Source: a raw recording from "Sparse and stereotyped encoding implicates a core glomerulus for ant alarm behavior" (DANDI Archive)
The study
The authors image odour-evoked calcium responses in the antennal lobe, the brain's first smell centre, of living clonal raider ants (Ooceraea biroi), to ask how alarm pheromones are represented across glomeruli and how alike this is between individuals.

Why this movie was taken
It is one of many recordings in which ants received alarm pheromones, general odorants or paraffin oil (negative control); this ant belongs to the unilateral alarm pheromone set. Here a worker 97-104 days into adulthood (ObirOrco-QF2, 15xQUAS-GCaMP6s, ie1-DsRed) was given 48% 4-methyl-3-hexanol, an alarm pheromone, from 2.3 to 7.3 s. GCaMP6s in olfactory sensory neuron axons brightens as calcium rises. Right antennal lobe; the caption gives up as lateral and right as anterior, but the picture may be rotated or mirrored. Left: fluorescence, dim planes brightened. Right: rise over the first two volumes, black 0% or less to white +333%; falls are not shown, and movement or depth drift can cause speckle, patches or bright edges. Two-photon maximum projection of 8 of 33 planes, 15 µm apart, 35-140 µm deep, so depth is lost and glomeruli may overlap. 40 frames, about 1.2 s apart, 0 to 47.18 s; 0.385 µm per pixel. Sideways shifts corrected; bleaching not.

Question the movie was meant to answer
Does fluorescence in the antennal lobe change around the odour stimulus, and if so where, when and for how long?

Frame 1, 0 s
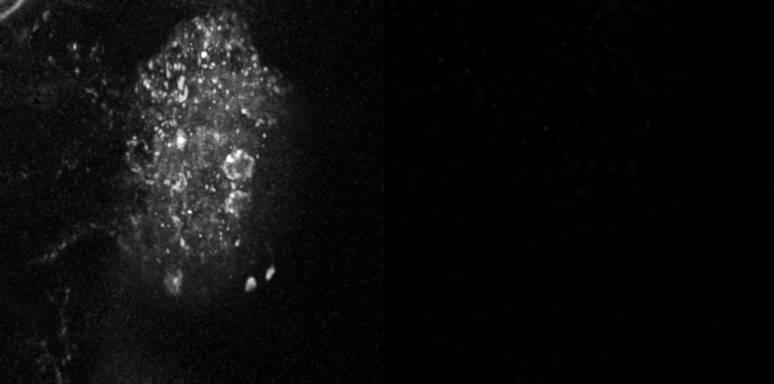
The right antennal lobe of this worker is at rest, and its olfactory sensory neurons (OSNs) have not yet met the odour. These neurons have their cell bodies in the antenna, where odorant receptors work with the co-receptor Orco as ligand-gated cation channels. When an odorant opens them, the OSNs fire, and calcium enters their axon terminals through voltage-gated channels and drives transmitter release. In insects generally, axons of OSNs sharing a receptor converge on one glomerulus, where they contact projection neurons and local interneurons. Clonal raider ants have roughly 500 glomeruli, so the set of active glomeruli could encode an odour's identity.

GCaMP6s here reports only the OSN input, not the output of the lobe. Its resting fluorescence outlines a dense, elongated neuropil with many puncta and a few ring-shaped profiles, probably axon swellings and glomeruli with brighter rims, though some bright spots may be autofluorescent. Resting brightness mixes expression, axon density and basal calcium, so bright structures are not necessarily active ones.

The rise map is almost empty, as it must be, because this volume is part of its own baseline. The alarm pheromone 4-methyl-3-hexanol, arriving at 2.3 s, will test which glomeruli receive input and how long their terminals keep calcium raised.

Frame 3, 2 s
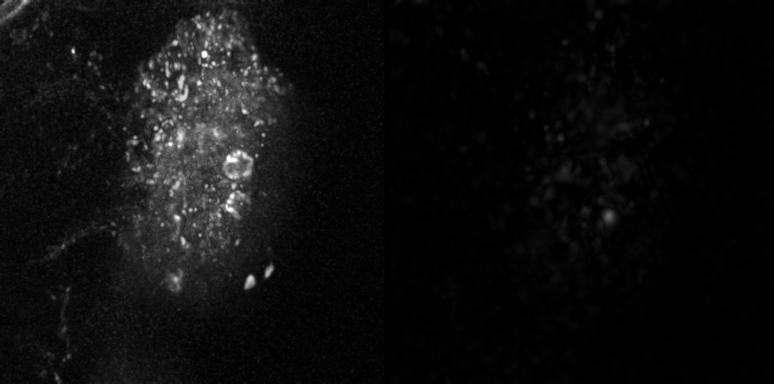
The lobe is probably still waiting for the odour. This volume begins at about 2.4 s, only a tenth of a second after the odour valve opened, which leaves little time for 4-methyl-3-hexanol to travel down the tubing to the antenna. Orco-based channels open within tens of milliseconds of odorant arrival in other insects, so the OSNs themselves would not be the slow step.

One compact, roughly round rise of about 100% does appear beside the lower ring-shaped glomerulus. It was absent a second earlier and stands out from the speckle. If it were neural, OSNs sharing a sensitive receptor would have begun firing and calcium would be entering their terminals at a single site. However, it reaches this size in a single volume, while faint patches appear across the rest of the lobe and several puncta and a bright mid-lobe structure change appearance in the fluorescence. The brain has therefore probably shifted slightly in depth, bringing a brighter punctum into an imaged plane, and that explains the spot at least as well as early input. Growth of the spot over the next volumes, in a fixed place, would favour an odour response instead.

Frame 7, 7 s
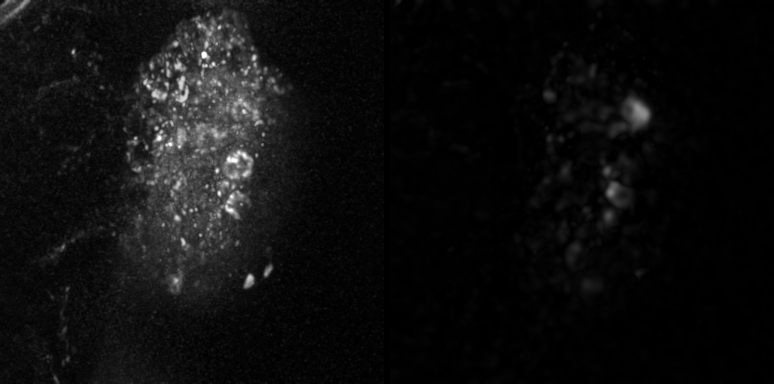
OSN terminals in a few glomeruli have now begun a calcium response to 4-methyl-3-hexanol. The strongest rise, already more than 100%, fills a rounded patch at the lobe's edge, beyond the upper ring-shaped glomerulus. Another lies between the two rings, brightest along one side, as expected if OSN terminals are concentrated in a glomerulus's outer shell. Both sites show a first faint rise of 20 to 30% one volume earlier, at about 6 s, and a small band beside the edge glomerulus builds with them. Most of the neuropil stays dim, fitting a sparse input from neurons with suitable receptors.

The earlier spot beside the lower ring held its place without growing, as an offset from baseline would.

The rise therefore begins about 4 s after the valve opens and just before it closes, so valve closure did not trigger it. That delay is far longer than receptor gating or GCaMP6s needs, so the odour probably reached the antenna late. Some puncta also change, so depth drift may contribute to the weaker patches, but the rings keep their form, which favours real activity at the two main sites.

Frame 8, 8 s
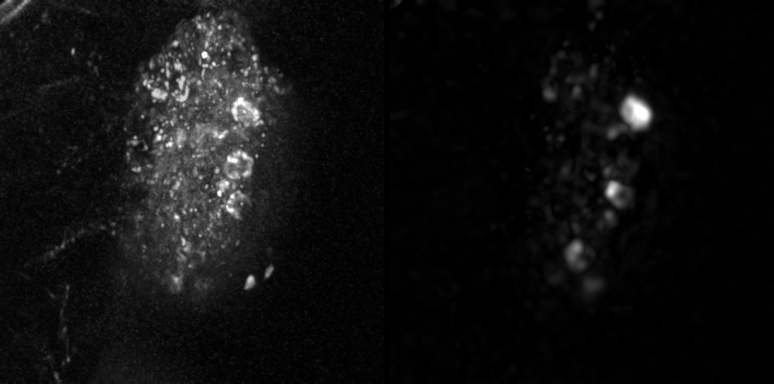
OSN input to the lobe is strengthening in a few discrete glomeruli, although the valve closed at about 7.3 s and this volume began more than a second later. The edge glomerulus now reaches the top of the rise scale, and its terminals appear in the fluorescence as a third ring that was barely visible before. The glomerulus between the two original rings more than doubles its rise in place, mostly along one side of its rim. A third, farther down the lobe and only a faint patch at 7 s, now shows a clear curved rise of about 150%.

Weaker compact rises climb in the same volume: one beside the edge glomerulus, one beyond the farther glomerulus and a group across the lobe from the edge glomerulus. Their shared timing suggests less sensitive glomeruli, though the responding area remains a small part of the lobe.

Growth in fixed places, with little change in the original rings, makes depth drift an unlikely cause and strengthens the odour-response reading. Late odour arrival, lingering odour and slow GCaMP6s kinetics could all carry the rise past valve closure. The unequal amplitudes may reflect differing receptor sensitivity. The spot beside the lower ring still does not grow, so it probably was not the response's onset.

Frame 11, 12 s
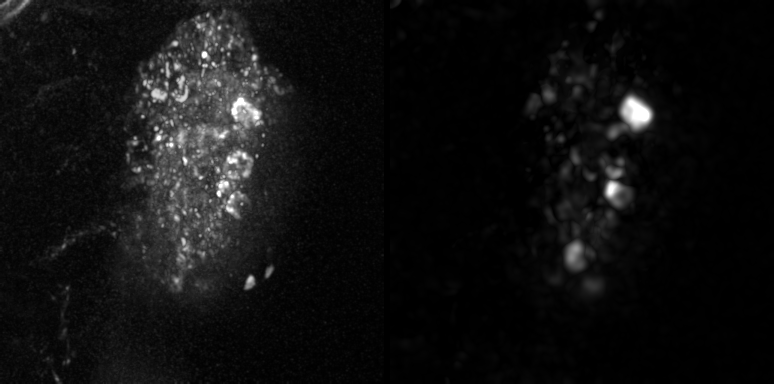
OSN terminals reach their peak calcium at about 10 to 11 s, 2 to 4 s after valve closure, and the response then begins to turn. The edge glomerulus is brightest at about 10 to 11 s; much of it sits at the top of the rise scale, but its ring is already dimming in the fluorescence by 12 s. The farther glomerulus peaks at about 200% near 10 s and slips to about 175% by 12 s. The middle glomerulus gains modestly along its already bright side until about 11 s and then holds near 310%. GCaMP6s normally decays over about a second or a few after strong firing, so its slowness alone probably does not explain calcium this high so long after closure. Lingering odour, prolonged OSN firing or slow calcium clearance are likelier. In flies, strong odour pulses do leave OSNs firing for seconds afterwards [PMC4994068].

A weaker arc also builds from 10 to 12 s between the middle glomerulus and the upper original ring. It starts later than the other responses, next to a spot present since 4 s, and borders a bright rim that is changing shape, so slight depth drift is likelier than late input to a less sensitive glomerulus. The strong input remains sparse.

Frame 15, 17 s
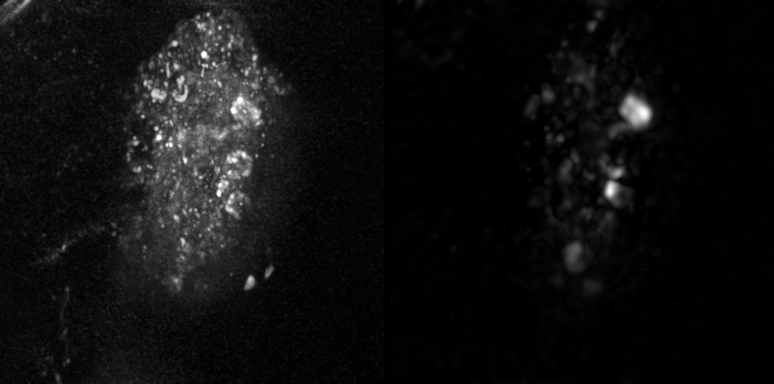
OSN input is waning, about 5 to 10 s after valve closure, but not evenly. The farther glomerulus fades fastest, losing about two-fifths of its rise between 12 and 17 s. In the edge glomerulus, terminal calcium falls more gradually: the rise drops back from the top of the scale, and its ring dims in the fluorescence. The slow decline suggests that firing is tapering as odour clears or receptors adapt, while terminals pump calcium out. Presynaptic inhibition by local interneurons, known in flies, could add to it. Uncorrected bleaching or slight drift could also contribute, but the original rings dim by only about 8%, so these are probably not the main cause.

The middle glomerulus is split. Its dimmer part, which overlaps the upper edge of the lower original ring, loses about half its rise, while its bright side slips by only a tenth, from about 310% to 280%. That bright side rose with the other responders and stays compact, so it is probably a group of terminals with slower recovery, perhaps a separate glomerulus seen through the projection, rather than a depth offset. The arc beside it strengthens by 13 s, then slips back a little, so it still cannot be assigned to odour input. No further glomerulus clearly joins.

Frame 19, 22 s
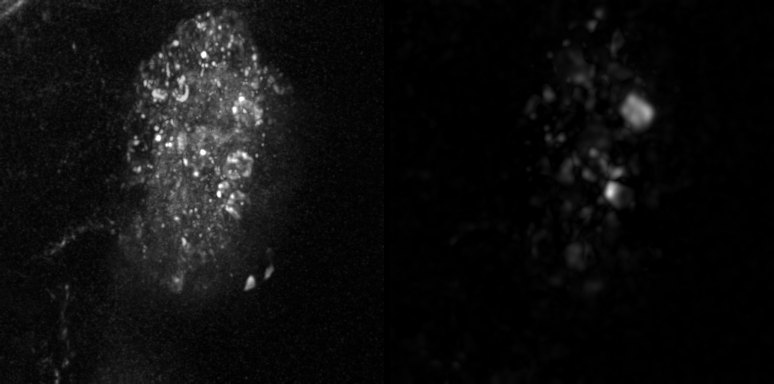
OSN input keeps declining, at different rates in the three glomeruli. In the edge glomerulus, terminal calcium falls to about half its peak but remains well above baseline at 22 s, about 15 s after valve closure, while its ring fades in the fluorescence. The farther glomerulus weakens more completely, to a faint patch at about a quarter of its peak, with its clearest drop in the last volume. If its neurons are less sensitive, falling odour concentration would silence them first, though a smaller response would also reach baseline sooner.

The middle glomerulus's bright side is the slowest to recover: it falls gently from about 280% to 240%, keeping three-quarters of its peak, while the dim part fades further. The separation strengthens the idea of two groups of terminals with different firing or calcium clearance, and the smooth fall is what recovering terminals should show.

From 19 s, small rises appear in mid-lobe, matched by a new bright punctum in the fluorescence. Their scattered, punctate form makes a slight depth shift likelier than newly recruited glomeruli. Such a shift could also exaggerate the last drop in the farther glomerulus and in the small site beside the edge glomerulus, which falls in the same volume, but not easily the edge glomerulus's steady decline.

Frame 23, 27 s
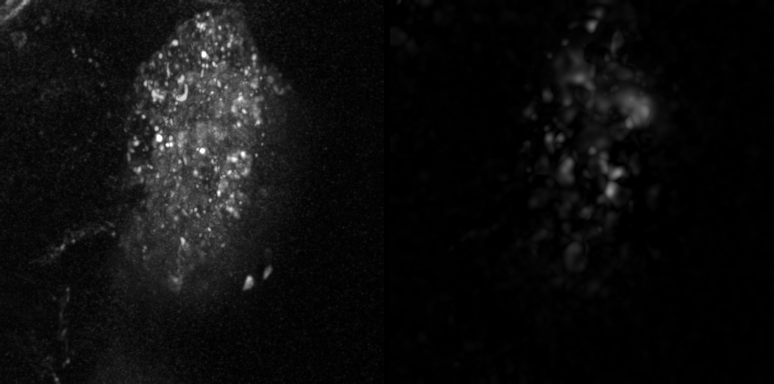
Terminal calcium in the edge glomerulus is still returning toward baseline, about 20 s after valve closure, but a depth shift now limits how much of this fall can be credited to physiology. Its rise dims gently to 24 s, then by 27 s loses its compact outline and becomes a diffuse crescent. Falling OSN firing and calcium extrusion should dim a glomerulus without reshaping it. Over the same volumes both original rings lose definition and new structures appear outside the lobe, so the brain has probably moved in depth.

The bright side of the middle glomerulus now falls faster, from about 240% to 150%, roughly half its peak, yet it stays compact and in place. Its terminals were already recovering, so this is probably the same late recovery, with the depth shift perhaps adding to the steeper step.

Patches in mid-lobe and toward the upper end strengthen together, far from the main responders; drift explains them better than new odour input. The farther glomerulus stays a faint patch, with no clear second response.

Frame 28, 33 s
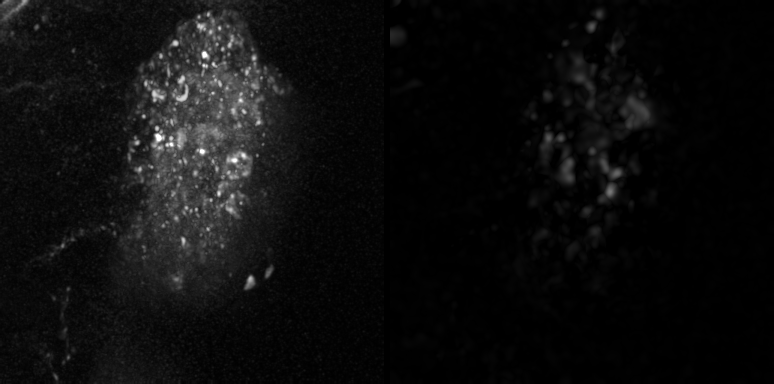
Calcium in the edge glomerulus's terminals has fallen to about a fifth of its peak, about 25 s after valve closure, though its rise is still near 70%. It holds roughly level at 27 to 28 s, while the neighbouring haze brightens, then dims to a weak patch by 33 s. The haze does not suggest renewed odour input, because it merges with surrounding patches as a small depth shift would produce. The later decline fits OSNs falling silent while their terminals extrude calcium, although depth change may hasten it.

The farther glomerulus's faint rounded signal becomes hard to distinguish from the background patches by about 30 s, so its response has probably ended.

The middle glomerulus now outlasts the edge. Its bright side, the lower of a bright pair beside the upper original ring, remains compact at over 110%, more than a third of its peak, so its terminals probably still hold odour-driven calcium. The upper member is the late arc and may be an offset.

The mid-lobe patches persist, weakening only slightly at 33 s. A fine process outside the lobe emerges, and the rings partly regain their outlines by 33 s, so the brain is still shifting in depth, perhaps partly back. These patches are therefore probably offsets from baseline, not sustained firing.

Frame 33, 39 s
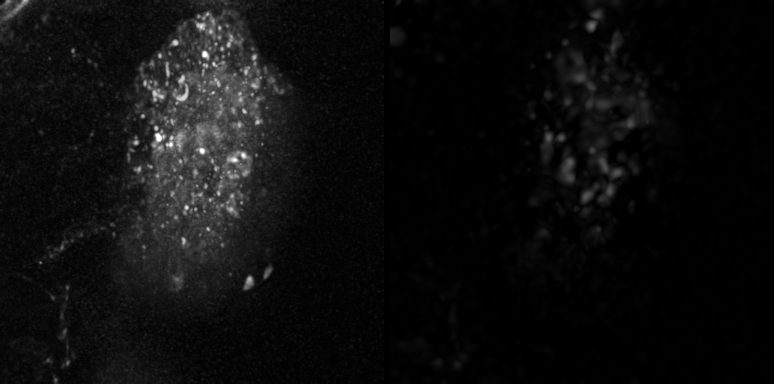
The edge glomerulus has now lost most of its odour-driven calcium, about 30 s after valve closure, and keeps about a tenth of its peak. Its terminals keep a weak, compact rise to 34 s, then that rise dims and breaks up by 36 s, leaving a faint haze and one small spot at 39 s. OSN firing has therefore probably stopped or nearly so, with calcium extrusion finishing the recovery, although the loss of shape suggests that depth drift contributes. Clipping no longer limits the reading.

The middle glomerulus's bright side recovers last. It falls from about 120% at 34 s to under 80% at 39 s, about a quarter of its peak, continuing the same gradual decline, which fits slow recovery of its own terminals better than a fixed offset.

From 36 s a faint band links the edge site with mid-lobe, and from 34 s another patch builds just beside the middle glomerulus. Neither follows a new stimulus, and a fine process outside the lobe also enters the rise map by 39 s, so drift is the likelier cause than renewed input. The older mid-lobe patches barely change while both glomeruli fade, which supports reading them as offsets. The farther glomerulus shows no clear return.

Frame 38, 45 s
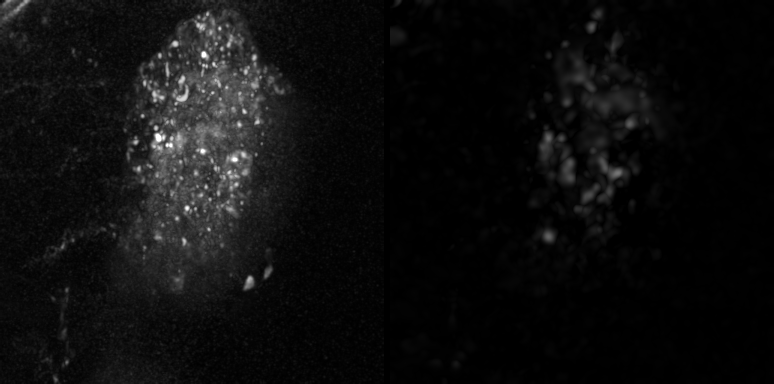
The edge glomerulus shows no second response: its terminals stay near baseline through 45 s, about 38 s after valve closure, with only a thin haze and the small spot remaining. The band toward mid-lobe strengthens slightly around 41 to 42 s, then softens without regaining the compact, rounded shape of the odour response. The middle glomerulus's bright side keeps sinking, to under a fifth of its peak, so its slow terminals are also close to rest. The farther glomerulus shows no return.

One new signal does appear. At 44 s a compact, round rise of about 100% arises abruptly near the lobe's margin, away from the three responders, and persists at 45 s, matching a new punctum in the fluorescence. It could be spontaneous calcium entry into an axon swelling, but a bright punctum moving into the imaged planes is likelier, especially as the fine process outside the lobe fades from the rise map over the same period. The patches around the middle glomerulus persist or vary as the nearby rings change, so they too probably reflect drift. None of these late rises should extend the odour response's estimated duration.

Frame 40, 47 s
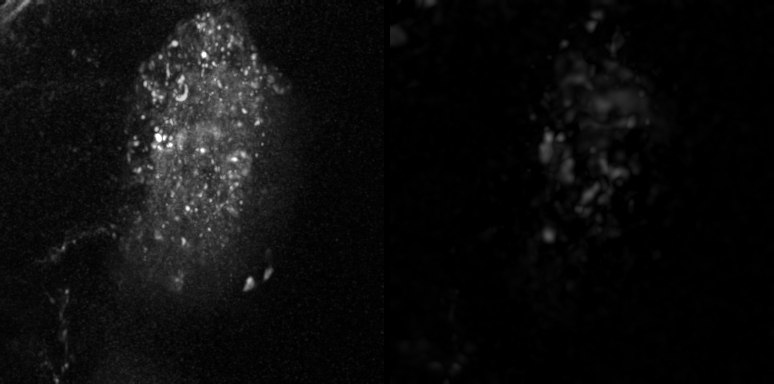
OSN input to the lobe stays quiet to the end of the recording, about 40 s after valve closure: none of the three main responders regains a rise, and the middle glomerulus's slow side falls to about a tenth of its peak. The marginal round spot holds its place with little change, about 3 s after it appeared. A brief calcium transient should have begun to decay by now, so this modestly favours a punctum moved into the imaged planes. A thin streak sharpens across mid-lobe while several nearby patches soften, and the fine process outside the lobe faintly returns, so slight tissue movement probably continues.

Across the movie, the most credible odour response is sparse calcium entry into OSN terminals of three main glomeruli and a few weaker sites. It begins at about 6 to 7 s, peaks around 10 to 11 s, then wanes: the farther glomerulus falls to a quarter of its peak by about 22 s, the edge glomerulus by about 30 s and the bright side of the middle one by about 39 s. In another recording of this ant with the same odour, the three main sites respond with the same onset and order of recovery while the scattered patches do not recur. Drift blurs the end points, and only paraffin trials could exclude a response to the air switch itself.

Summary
OSNs carry odour information from the antenna into the antennal lobe, where, in insects generally, neurons sharing a receptor converge on one glomerulus. GCaMP6s reports calcium entering their terminals, so this movie shows the lobe's input, not its output. At rest, two ring-shaped glomeruli stand out and the rise map is nearly empty. A small spot at 2 s never grew and was probably a depth offset. OSN terminals begin to brighten at about 6 to 7 s, and by 8 s three glomeruli are clear: a strong one at the lobe's edge, one between the rings and a weaker one farther down, with a few fainter sites joining them. Their signal peaks at about 10 to 11 s, after valve closure, then wanes at different rates: the farther glomerulus first, then the edge glomerulus, and last the bright side of the middle one, which declines smoothly to near rest by 47 s. Depth drift probably explains most scattered patches after about 19 s, and no response returns.

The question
Largely answered. Fluorescence does change around the stimulus, strongly in three glomeruli and weakly at a few other sites, while most of the lobe stays dim. The 8 s frame shows this best against 0 s: rises are compact, the original rings keep their form, and the edge glomerulus appears as a new ring. Onset is at about 6 to 7 s, about 4 s after valve opening and just before closure. Signals fall to a quarter of peak at about 22 s (farther), 30 s (edge, whose peak is clipped) and 39 s (middle, bright side), so the response lasts roughly 15, 25 and 30 s. Another recording of this ant with the same odour shows the same three sites, onset and order of recovery, without the scattered patches. Drift still blurs the end points. Without paraffin trials, the response cannot be firmly separated from one to the air switch. Sparse input fits other work in this species, where alarm pheromones activate only a small fraction of about 500 glomeruli [PMC11265976].

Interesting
1. The edge glomerulus was barely visible at rest yet responded most, while the two bright rings showed no comparable response. Resting brightness may reflect expression or basal calcium rather than sensitivity to this odour. Confidence is fairly high for the contrast, low for its cause. Compare anti-GFP staining of total GCaMP6s with responses to other odours.

2. Terminal calcium outlasted the valve pulse by many seconds and fell at different rates between glomeruli, in the same order in this ant's other recording. Odour may linger, or OSNs may differ in sensitivity, firing or calcium clearance; in flies, strong pulses leave OSNs firing for seconds [PMC4994068]. Confidence is fairly high for persistence and order, low for mechanism. Measure odour at the antenna with a photoionisation detector, record from sensilla and vary dose.

3. One side of the middle glomerulus recovered slowest of all, while the part overlapping the lower ring faded early. Both of this ant's recordings show the slow side, so a depth offset is unlikely. It may be a distinct group of terminals or a separate glomerulus overlapping in the projection. Confidence is moderate for the slow recovery, low for the anatomy. Image single planes at finer depth spacing with a calcium-insensitive marker in the same axons.

